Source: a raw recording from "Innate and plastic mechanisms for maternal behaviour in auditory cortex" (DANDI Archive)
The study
Isolated mouse pups emit ultrasonic distress calls, and virgin females can learn to retrieve them while co-housed with a mother and litter. The authors imaged excitatory or inhibitory neurons in the auditory cortex of female mice during tones, pup calls and tempo-morphed calls, to ask how much call sensitivity is innate and how experience and oxytocin shape it.

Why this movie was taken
It is one of many recordings made at baseline and at stages of co-housing. This C57BL/6 virgin is at baseline, before meeting pups. Two-photon imaging in vivo shows a calcium indicator (type not given) in inhibitory neurons; a cell brightens as calcium rises with firing. Prototypical calls (most common interval between syllables) and non-prototypical calls were played; the session name lists j8a (prototypical), j1a and j3a (non-prototypical). Sound times are not stored, so no brightening can be tied to a particular call. One grey panel, 232 frames about 0.26 s apart, 0 to 59.14 s; this is an excerpt (raw frames 505-738 of 1220), so 0 s is not the recording's start. Three-frame running mean (0.8 s) and light smoothing blur fast events; contrast is fixed. No motion or bleaching correction; scale unknown; the picture may be rotated or mirrored. Not chosen for its content; it may be uneventful.

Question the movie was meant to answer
Do inhibitory neurons in the auditory cortex of a pup-naive female change their calcium signal while pup calls are played, and if so, which cells and how?

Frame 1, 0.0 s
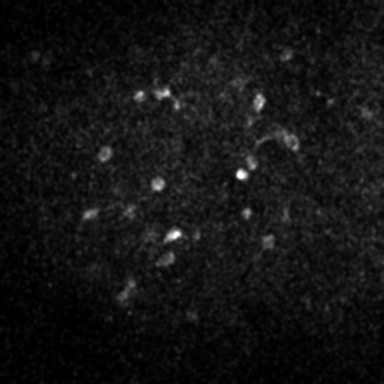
The inhibitory neurons of this pup-naive female's auditory cortex sit among many more excitatory cells that carry no indicator here, so only about twenty scattered cell bodies stand out against dim, grainy neuropil. Inhibitory neurons release GABA onto excitatory cells and onto one another. In other auditory cortex work, they are driven by sound through thalamic and local excitatory input, and they sharpen the timing and selectivity of responses. Firing opens voltage-gated calcium channels, and the indicator brightens within a fraction of a second and then fades more slowly as calcium is cleared.

Several somata are rings with darker centres, such as the one with a curved process, probably a dendrite, reaching toward its neighbours; this fits indicator in the cytoplasm but kept out of the nucleus. Two cells are brightest: a compact, round one touching a dimmer neighbour, and a tapered one farther away. They may be firing now, but high expression, good focus or a filled nucleus would look the same, so one frame cannot separate activity from resting brightness. The compact cell's evenly filled body makes heavy expression a real possibility.

The test is whether individual cells rise and fall from these levels while calls play, together or separately, before any maternal experience.

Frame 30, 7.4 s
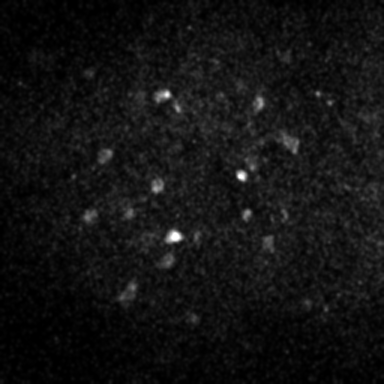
The two brightest inhibitory neurons vary on different schedules, which suggests separate activity rather than one shared surge. The compact cell dims by about 2.6 s, is bright again from 3.6 to 6.1 s, then eases slightly. The tapered cell is weaker at 3.6-4.9 s, then brightens through 6.1 and 7.4 s. If these are calcium changes, each cell probably passed from sparser to denser firing as its own excitatory and inhibitory inputs shifted. High expression may still explain the compact cell's strong baseline.

Tissue movement limits that reading. Cell bodies shift slightly together, the curved dendrite fades from view, its parent soma loses its clear ring, and the tapered cell becomes rounder, all of which suggest a change in focal depth. The small soma beside the upper pair fades almost completely, as does the compact cell's neighbour; leaving the focal plane explains this at least as well as falling calcium. Most other cells show no clear rise, so no population-wide response is evident.

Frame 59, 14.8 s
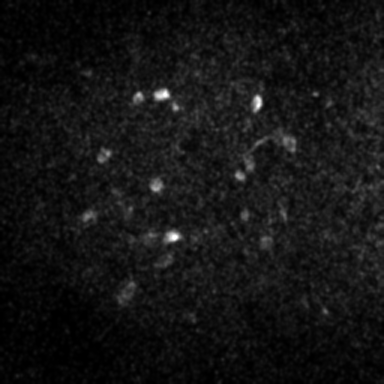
The inhibitory neurons diverge further, and returning landmarks make some of this easier to read as activity. The curved dendrite reappears from 11.3 s and is clear by 14.8 s, along with its ringed soma, the compact cell's neighbour and the small soma beside the upper pair. Tissue has probably moved back toward the opening focal plane, which supports the earlier view that focus caused those cells to fade.

The compact cell nevertheless dims in two stages. It loses more than half its signal by 9.7 s, rebounds within about half a second at 10.2 s, then sinks from 12.3 s to a lower level by 14.8 s. It was among the brightest when the dendrite was last in view, so a real fall in calcium is likely, and the abrupt rebound suggests a fresh burst of spikes on the way down. The oval cell brightens from about 12 to 14.3 s, probably as its firing rises, though its narrowing outline leaves focus possible. The tapered cell dips near 11 s, recovers by 13.3 s and eases. The larger cell of the upper pair has gained about half again since 7 s, through calcium or better focus. These differing courses suggest cell-specific input, not a population-wide response.

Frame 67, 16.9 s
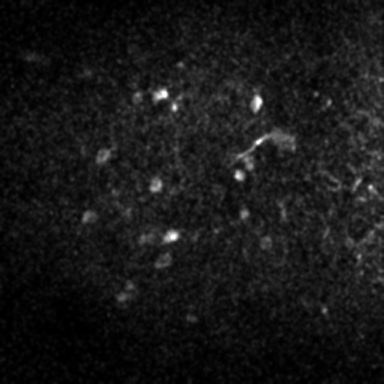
Inhibitory processes on the dendrite's side of the field probably share a brief surge of calcium, with a change in depth mixed in. The curved dendrite fades slightly until 15.9-16.1 s, then brightens about threefold by 16.9 s and shows more of its length. Fine, branching processes emerge toward the field edge over the same interval, and the diffuse neuropil there brightens by about 45%. The oval cell dips and recovers.

A shift in depth can swap one set of processes for another, but it does not easily brighten so wide a region at once. A burst of local input, perhaps linked to sound or arousal, is therefore at least as likely. The ringed soma taken as the dendrite's parent does not brighten and loses its ring, which argues for movement. However, a blurred body lying between that soma and the dendrite brightens with the dendrite, so it may be the true source or a swollen stretch of the same process. The large ringed soma farthest from the dendrite also breaks into two patches, so some tissue movement, possibly with tilt, is likely.

The compact cell regains brightness by 15.9 s, before the processes appear, so its rise is probably a separate bout of firing. The tapered cell stays bright, and most other somata show no matching surge.

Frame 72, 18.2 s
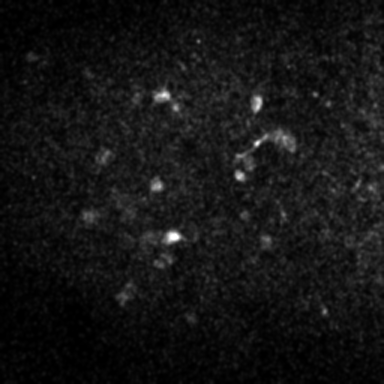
The calcium surge in the inhibitory processes beyond the dendrite is probably clearing. The fine processes fade mostly between 17.2 and 17.9 s, the diffuse neuropil around them loses most of its rise by 18.2 s, and the thicker curved dendrite falls more slowly, still bright at the end of the interval. A fast rise followed by a fall over about a second, slower in the thicker dendrite, fits calcium entry and clearance.

Tissue movement still contributes. Over the same interval the ringed soma beyond the dendrite regains its rounded form, while a ringed soma across the field blurs from 17.7 s, so the focal plane has probably shifted unevenly. The small soma beside the upper pair and the one below the compact cell also weaken, through either cause.

The tapered cell goes the other way, brightening and filling out between 17.4 and 17.9 s. Firing may be loading it with calcium, but a short process appears at its edge, so better focus could contribute. The compact and oval cells ease slightly, so the surge was regional, not shared by every cell.

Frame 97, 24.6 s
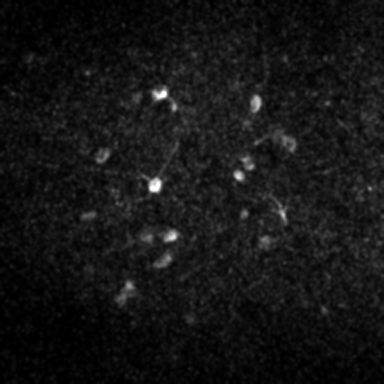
A mid-field inhibitory neuron, between the upper pair and the tapered cell, probably starts a strong burst of firing, the clearest activity so far. Its round soma holds a steady, moderate level through 24.1 s, then more than doubles by 24.6 s. A long, thin process toward the upper pair and a shorter one appear with it. Spikes invading the dendrites from the soma would load both with calcium together. Because the soma keeps its position, focus alone is a poor explanation, though it may help reveal the processes.

A branching process beyond the compact cell also brightens, which could reflect shared input. However, its source soma is not identifiable, and a mid-left soma flattens at the same time, so tissue movement remains possible there.

Before this, the compact cell dims until about 21 s and rebounds more than twofold by 22.5 s. The tapered cell brightens with it, and a faint body beside the tapered cell appears for about a second. Three cells rising together suggests a brief shared input, while the mid-field neuron takes no part. The tapered cell then fades by 24.6 s. Activity thus involves small groups as well as single cells, and no bout can be tied to a call.

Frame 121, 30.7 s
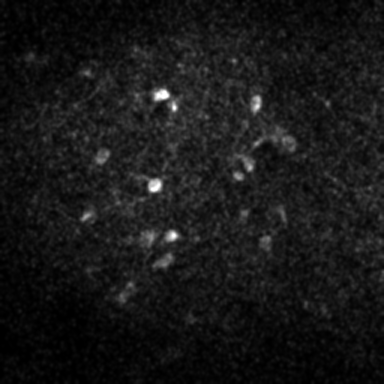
The mid-field neuron fires in repeated short bouts. Its first burst peaks just after 24.6 s and is mostly gone by 26.4-27.4 s, when the soma shows a faint ring of cytoplasm around a darker centre. A second rise peaks near 28 s and falls away by 30.2 s, and a third starts abruptly, so the soma is bright again at 30.7 s. It keeps its place throughout, so calcium clearance followed by renewed entry fits better than focus. Its shorter process reappears at 27.6 s, as the second rise begins, and again with the third, which supports spikes carrying calcium into the dendrites, though the long process returns only faintly.

The tapered cell peaks as the mid-field cell falls, bright at 25.6-27.6 s and weaker afterward, which supports separate inputs. The compact cell ends dimmer.

At 30.7 s the small body of the upper pair and the surrounding neuropil also brighten, while the larger upper cell holds its level. A shared input, from sound or arousal, could do this, but the compact and oval cells barely join, and the mid-left soma changes shape, so movement may contribute.

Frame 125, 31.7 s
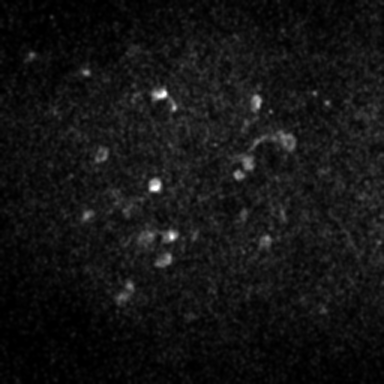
The mid-field neuron's third bout of firing peaks and is already winding down. Its soma is brightest near 31.0 s and has lost about half of its rise by 31.7 s, while its fine processes, clear at 31.0 s, are nearly gone by 31.5 s. Thin dendrites can clear calcium faster than a soma, so this order fits a short burst, though movement may help hide them: the mid-left soma turns from filled to a clear ring over the same second, and the curved dendrite becomes more continuous with the soma beyond it.

The surrounding neuropil brightens by about a third up to 31.0 s and is back at its earlier level by 31.7 s. So wide and brief a change fits a shared input to many inhibitory processes better than a change of depth, though the two could occur together.

In the upper pair, the smaller body dims and narrows as a thin process joining it to the larger cell emerges by 31.5 s. The "pair" may therefore be one neuron with a swollen or steeply angled dendrite, so its brightening at 30.7 s need not mean two cells shared an input.

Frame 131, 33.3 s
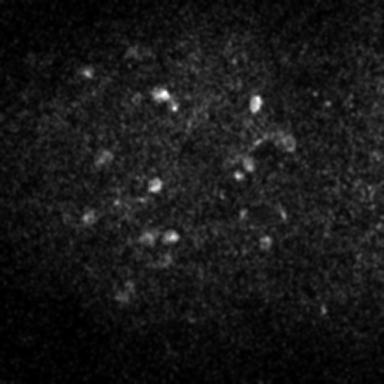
The mid-field neuron's third bout of firing is probably ending. Its soma levels off through 32.5 s, then drops by 32.8-33.0 s, showing a ring-like, patchy interior. Calcium clearance as spiking slows would explain this, but the focal plane is moving too. At 32.5-32.8 s the mid-left soma changes from an open ring through a flattened form to a diffuse patch, and the soma below the tapered cell fades almost completely.

The oval cell does the opposite, filling and brightening from 32.3 to 33.3 s. It may be starting to fire, though better focus could contribute. The tapered cell rises briefly to 32.8 s and eases again, so somata still follow separate courses.

Neuropil and fine processes brighten by about 30% between 32.8 and 33.3 s, most visibly between the mid-field and mid-left somata but also across the rest of the field. The rise at 30.7 s was equally broad. Shared input to inhibitory processes could produce both, and tissue moving to another depth could add to them; reshaped somata show that movement is present without showing that it causes the brightening.

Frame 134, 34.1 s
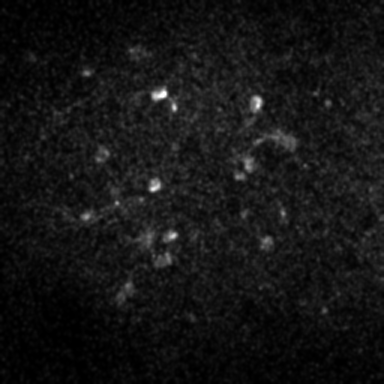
The broad brightening of inhibitory processes subsides from 33.5 s, returning to near its earlier level by 34.1 s, while the somata show no clear new burst. Tissue is moving as well. From 33.5 to 34.1 s the tapered cell narrows and its diffuse neighbour blurs, while the soma just below the pair sharpens. The oval cell's filled body turns patchy and ring-like as a short process appears beneath it, so focus probably contributed to its brightening at 33.3 s.

The soma lying beyond the mid-field neuron, toward the left edge, now shows thin processes on both sides, one beaded and running toward the mid-field cell. This dendrite accounts for part of the neuropil rise there, but not for the rise over the rest of the field, so shared input remains possible.

The mid-field neuron rises slightly near 33.5 s and eases, staying moderately above the level it held before its first burst; weak continued firing may be sustaining its calcium. The compact cell dims abruptly after 33.8 s while its neighbour persists, which could be calcium clearance, but the small soma below it fades too, leaving movement possible.

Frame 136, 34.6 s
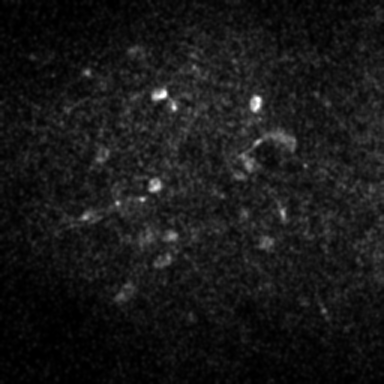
Inhibitory processes brighten again over much of the field, within about half a second. The diffuse neuropil gains about 20%, the curved dendrite's outer part sharpens until it reaches the edge of the compact cell, and processes emerge on the far side of the left-edge soma and near two other field edges. A shared input reaching many dendrites could do this, as could a new depth. Movement clearly plays a part, because the tapered cell, its diffuse neighbour and the compact cell's neighbour fade or change outline at the same time.

The left-edge neuron's beaded process now shows a stronger swelling close to the mid-field soma. Beaded dendrites are common in cortical interneurons, but whether the two cells touch, or whether this swelling belongs to the mid-field cell, is unclear.

The mid-field soma keeps about the same brightness and becomes ringed by 34.6 s, so no new bout is evident there. The oval cell brightens by about a third over the last step as the process beneath it vanishes. Renewed firing, perhaps from the same input, is possible but not separable from movement.

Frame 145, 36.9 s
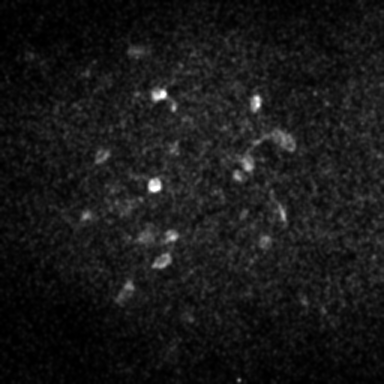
Inhibitory processes share a broad surge, and several somata fire around it in turn. The neuropil peaks near 34.8 s, together with the curved dendrite and the left-edge neuron's beaded process, and subsides by 35.6 s. The oval cell reaches its brightest level so far at 35.1 s and then declines over about two seconds, a fast rise and slower fall that fit a spike burst followed by calcium clearance. The tapered cell doubles abruptly between 34.8 and 35.3 s, holds to 35.8 s and fades by 36.4 s, with the same kind of shape, though its lengthened outline means focus may add to the rise.

The mid-field neuron starts a new bout last. Its soma stays moderate and ringed through 35.8 s, then fills and becomes one of the brightest by 36.4-36.9 s, with little change in position. The branching process beyond the compact cell brightens with it and the neuropil rises again, as at 24.6 s, so the two may share an input. The beaded process fades over the same period, which suggests its swelling belongs to the left-edge cell.

By 36.9 s the compact cell's neighbour and the soma below the tapered cell are better defined, so depth has also shifted. Somata remain staggered, although their processes surge more broadly.

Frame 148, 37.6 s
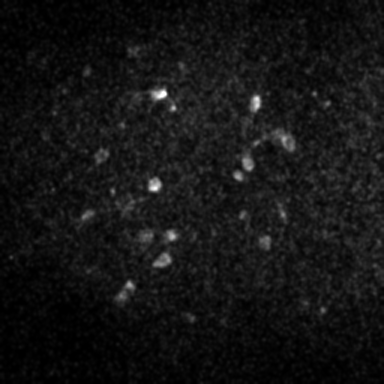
The mid-field neuron's latest bout of firing is brief and already easing. Its soma dims in steps from 36.9 to 37.6 s, keeping its place while its filled body turns patchy. Calcium clearance after spiking would do this. The branching process beyond the compact cell and the surrounding neuropil weaken over the same second, as they would if a shared input had ended.

Depth is shifting too, though. The process beneath the oval cell and the one between the left-edge and mid-field somata return at 37.4-37.6 s, as they did near 34 s. Meanwhile the large ringed soma splits into two patches and the mid-left soma fades. The mid-field soma also turned ring-like near 33 and 34.6 s, when the section may have crossed its dark nucleus. Focus may therefore exaggerate its apparent bouts.

The process now ends nearly at the mid-field soma's edge, so it could belong to either cell.

The compact and oval cells hold fairly steady.

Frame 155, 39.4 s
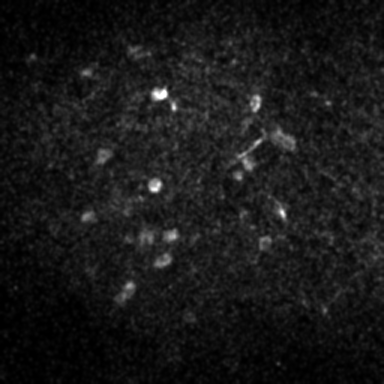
Inhibitory processes brighten broadly again, while their somata show only small changes. From 38.7 to 39.4 s the neuropil gains about a fifth, mostly in the half of the field around the upper pair. The curved dendrite more than doubles and extends as a straighter segment, and the branching process beyond the compact cell brightens with it. A shared input reaching many dendrites could do this. Tissue has also shifted, because the ringed soma beyond the dendrite had lost its ring by 38.4-38.9 s, and the compact cell and its neighbour blur as the processes emerge. The dendrite brightened without that soma at 16.9 s too, which fits either a recurring depth or a dendrite that belongs to the blurred body between them. Movement often accompanies arousal, so both causes may act together.

The dendrite now runs past the compact cell's edge, so their apparent meeting is probably a crossing, not a contact.

The mid-field soma is fairly bright and round and rises slightly by 39.4 s. The upper pair's larger cell remains brightest. The oval cell dims into a ring, through calcium clearance or focus.

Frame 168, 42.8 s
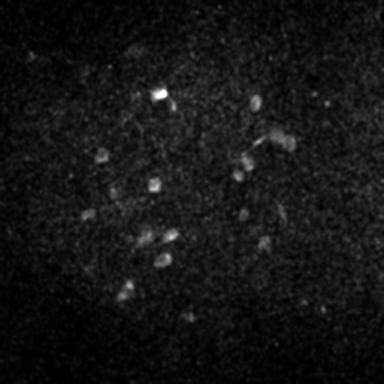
The branching process beyond the compact cell and the mid-field neuron brighten again, while the tissue probably drifts back toward the opening depth. The process dips slightly near 40 s, reaches a second peak at 41.2-41.5 s, when the curved dendrite is already shorter, then fades almost away by 42.8 s. The mid-field soma eases by 41.0 s, brightens by nearly half at 41.7 s, then dims. It is ringed at both times, so brighter cytoplasm around the same dark centre suggests a calcium rise, not just loss of the nuclear section. The process and the soma lie far apart but peak within about half a second, as they did near 24.6 and 36.4 s, so a shared input is possible.

The curved dendrite loses its straight outer segment by 41.0 s and looks again like a short arc. The compact cell and its neighbour regain their outlines, the small soma below them emerges and the mid-left soma becomes a ring. These changes point to movement, but the process brightens while the dendrite fades, so one change of depth does not explain both.

The oval cell peaks earlier, near 40.5 s, but fills in as it does, so focus may contribute. Other somata do not join.

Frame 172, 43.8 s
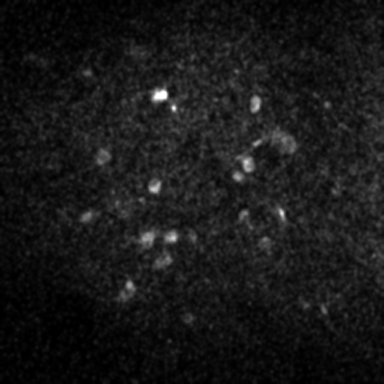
The larger, ringed cell of the touching pair, the one nearer the curved dendrite, may have a small calcium rise, but a shift of the focal plane is mixed in. It brightens by about a third from 43.0 to 43.5 s, then eases. Its elongated outline becomes a round ring as it rises, so a more central section through the soma could do much of this. The compact cell touching it gains only briefly. Elsewhere, the soma below the tapered cell loses its ring, a faint body appears beside the tapered cell, and the mid-field soma dims slightly into a crescent.

The branching process brightens from a spot at 43.3 s to a streak by 43.8 s. The curved dendrite is still short at 43.5 s but starts to brighten and lengthen by 43.8 s. The two rose together near 39.4 s as well, so this may be another shared input to dendrites or a return to the same depth.

The upper pair's smaller body shrinks to a bright point as its link fades, strengthening the idea that it is a dendrite cut across, not a second soma.

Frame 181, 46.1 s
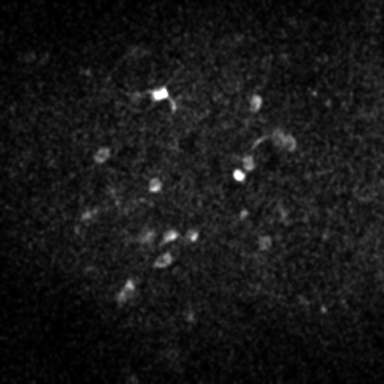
The compact cell, the smaller and rounder member of the touching pair, probably fires a strong burst. It is dim at 45.1 s, rises through 45.6 s and is among the brightest by 46.1 s, about three times its earlier level, keeping nearly the same place, while its ring-shaped partner holds steady. Calcium entry confined to one neuron of the pair fits better than focus, though the tissue is also moving.

The faint body beside the tapered cell vanishes by 45.1 s, then returns as a bright compact soma at 45.6-46.1 s, in step with the compact cell. These two also brightened together near 22.5 s, so a shared input is likely. The tapered cell sharpens slightly and its diffuse neighbour blurs, so focus may add to the second rise.

The curved dendrite straightens and lengthens at 44.0-44.5 s, together with a brief rise in the neuropil, and both subside before the burst, so they belong to a separate event, from shared input or a change of depth. The larger cell of the upper pair has climbed to more than twice its opening level, through slow calcium build-up or slowly improving focus. Its smaller body is now a curved process continuous with it, strongly supporting a dendrite.

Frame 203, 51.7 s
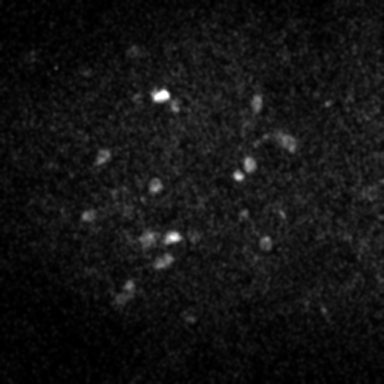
The compact cell of the touching pair probably winds down its burst unevenly. It is dimmer by 48.9 s, partly recovers by 49.9-50.7 s and drops again at 51.7 s, in almost the same place. Calcium from a single burst should clear faster than this, so firing probably continued at a falling rate or resumed briefly. Its ringed partner brightens from 48.9 s, peaks near 49.2 s and becomes a filled oval, which could be its own activity, but the shape change favours focus.

The mid-field soma slowly dims into a faint ring with its place kept, fitting less firing. The compact soma beside the tapered cell peaks near 46.6 s, fades to a crescent by 47.9 s and is almost gone by 51.7 s. It falls faster than the compact cell but in the same direction, as two cells sharing an input and firing for different lengths of time would. The tapered cell itself brightens at 47.9-49.2 s, dips, then rises again, on its own course.

The upper cell's dendrite repeatedly loses and regains its link, and the curved dendrite shortens by 51.7 s, so depth still drifts. No population-wide response is evident.

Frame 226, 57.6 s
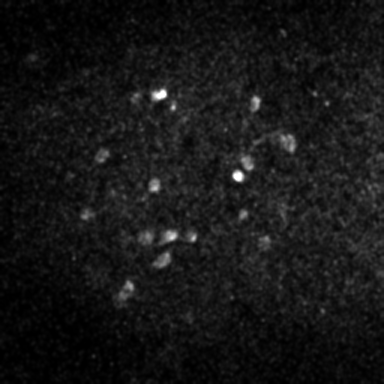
The compact cell of the touching pair probably fires another strong burst. It is at a low near 53.8 s, climbs through 54.8 and 55.6 s, and is one of the brightest cells at 56.6-57.6 s, in nearly the same place. A climb lasting about three seconds suggests calcium building up over repeated spikes. Its ringed partner loses its filled look and weakens, so focus or contamination from that neighbour is a poor explanation.

The compact soma beside the tapered cell returns with it, faint through 54.8 s and clear from 55.3 s. The two also brightened together near 22.5 and 46 s, so a shared input or coupling between them is now a reasonable reading. However, the soma changes shape and the curved dendrite lengthens by 57.6 s, as at 44 s, so a recurring depth could contribute to its return.

The tapered cell dims unevenly, and the mid-field soma stays moderate and ringed. Activity remains confined to a small group of cells.

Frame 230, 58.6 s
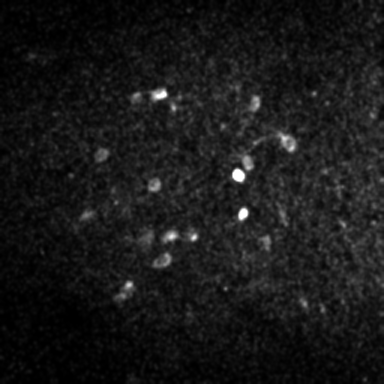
A regional surge sweeps inhibitory neurons on the dendrite's side of the field. The small soma beyond the touching pair, away from the curved dendrite, shows the steepest rise in this excerpt: dim at 57.6 s, clearly brighter at 57.9 s and among the brightest by 58.1 s, in the same place. The running mean slows this rise, so calcium probably entered within a fraction of a second, and good focus never made it this bright.

It does not act alone. The ringed soma beyond the curved dendrite brightens by about half over the same second, the compact cell of the touching pair climbs further, and the neuropil across that side gains roughly half or more, while the opposite side hardly changes. So wide a rise fits a shared input to neighbouring inhibitory neurons and their processes, perhaps from sound or arousal. The compact cell began climbing about three seconds earlier, so this input can only have boosted its burst. Display clipping hides any later change in the two brightest cells.

Tissue may be moving too, because the ringed soma's outline and the dendrite sharpen. The compact cell's partner and the mid-field soma show no comparable surge, so the event is regional, not universal.

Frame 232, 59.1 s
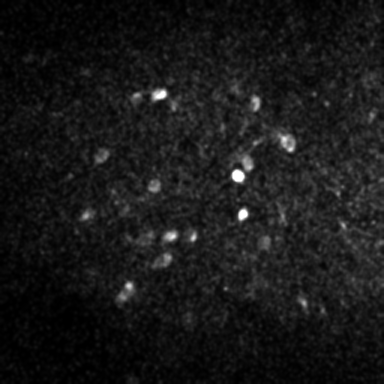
The bursting inhibitory neurons, the compact cell of the touching pair and the small soma beyond it, still hold high calcium as the excerpt ends. Both stay at the display limit in the same places, so the small cell has now been bright for about a second since its abrupt rise. The ringed soma beyond the curved dendrite reaches its brightest level of the excerpt, and the neuropil on that side stays raised. Continued spiking or slow calcium clearance would both do this, and clipping hides which in the two brightest cells.

Tissue movement may explain other changes. The curved dendrite breaks up near the ringed soma while that soma keeps its clear ring, the soma below the tapered cell loses its ring, and the compact soma beside the tapered cell narrows to a crescent.

Over this minute, some inhibitory neurons of this pup-naive female probably fired in separate bouts, clearest in the mid-field cell, while others rose together: the compact cell with the soma beside the tapered cell, and at the end a regional group. Without sound times, the movie cannot show whether calls drove them or whether the activity was spontaneous.

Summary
Inhibitory neurons release GABA onto excitatory cells and one another, and in other auditory cortex work they sharpen responses to sound. Spikes open voltage-gated calcium channels, so the indicator brightens quickly and fades as calcium is cleared.

In this pup-naive female, some inhibitory neurons probably fired in separate bouts and others in small groups, over a low background. The mid-field neuron was steady until 24.1 s, more than doubled by 24.6 s with two processes lighting up, then rose again near 28, 31, 36.6 and 41.7 s before settling lower. The compact, round cell of the touching pair was bright at the start, sank unevenly, and burst near 22.5 s, at 46 s and from about 54.3 s. A soma beside the tapered cell brightened with it each time. At 57.6-58.1 s the small soma beyond the pair rose abruptly, and the ringed soma beyond the curved dendrite and the neuropil around them rose too. The larger upper cell climbed slowly to more than twice its opening level, through calcium or drifting focus.

Diffuse neuropil and dendrites also brightened together for about a second or two at a time, near 17, 31, 33.5, 34.8, 36.6, 39.7 and 44 s, in different parts of the field. Brain movement reshaped somata at some of these times and probably explains part of the change.

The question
The movie answers it partly. Some inhibitory neurons do change their calcium signal in a session in which calls were played. The best-supported are the mid-field neuron (24.1-26.4 s and its later bouts), the compact cell (45.1-46.1 and 54.3-57.6 s) and the small soma (57.6-58.1 s), because each rose far above its earlier level while keeping nearly the same place. The oval cell's rise to 35.1 s and slower fall also looks like a burst, but it and the tapered cell changed shape as focus shifted. Most somata showed no clear rise, and no event included every cell, but the neuropil surges were shared over wide regions.

Whether calls drove any bout cannot be answered: sound times are missing, so spontaneous or arousal-related firing fits equally well. Nor can call types be compared.

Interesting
1. The compact cell and the soma beside the tapered cell brightened together near 22.5, 46 and 55-57 s (correlation about 0.8 after slow trends are removed). In another baseline recording of the same field in this animal, these two and the small soma also rose and fell together (0.75-0.79). They could share input, or gap junctions, which couple and help synchronise cortical interneurons (PMC5511827). Confidence is moderate for the joint activity, low for the cause. Motion-corrected correlations over all recordings, then paired recordings, would test it.

2. The mid-field neuron's processes brightened with its soma at 24.6 s, and at least one returned with its rises near 28 and 31 s. Spikes may carry calcium into its dendrites. Confidence is moderate, because the long process was inconsistent. Fast volumetric imaging with a calcium-independent structural label would separate calcium from focus.

3. The neuropil surges exposed the curved dendrite near 17, 34.8, 39.7 and 44 s. They raised the signal over wide areas and did not track sideways shifts of the tissue, so calcium in many inhibitory processes seems likely, but changes in depth cannot be excluded. Sound or arousal could drive them; in other auditory cortex work, arousal raised activity in some somatostatin neurons and lowered it in others (PMC10216262). Sound times, pupil and body tracking, and a structural label to measure depth would test this.

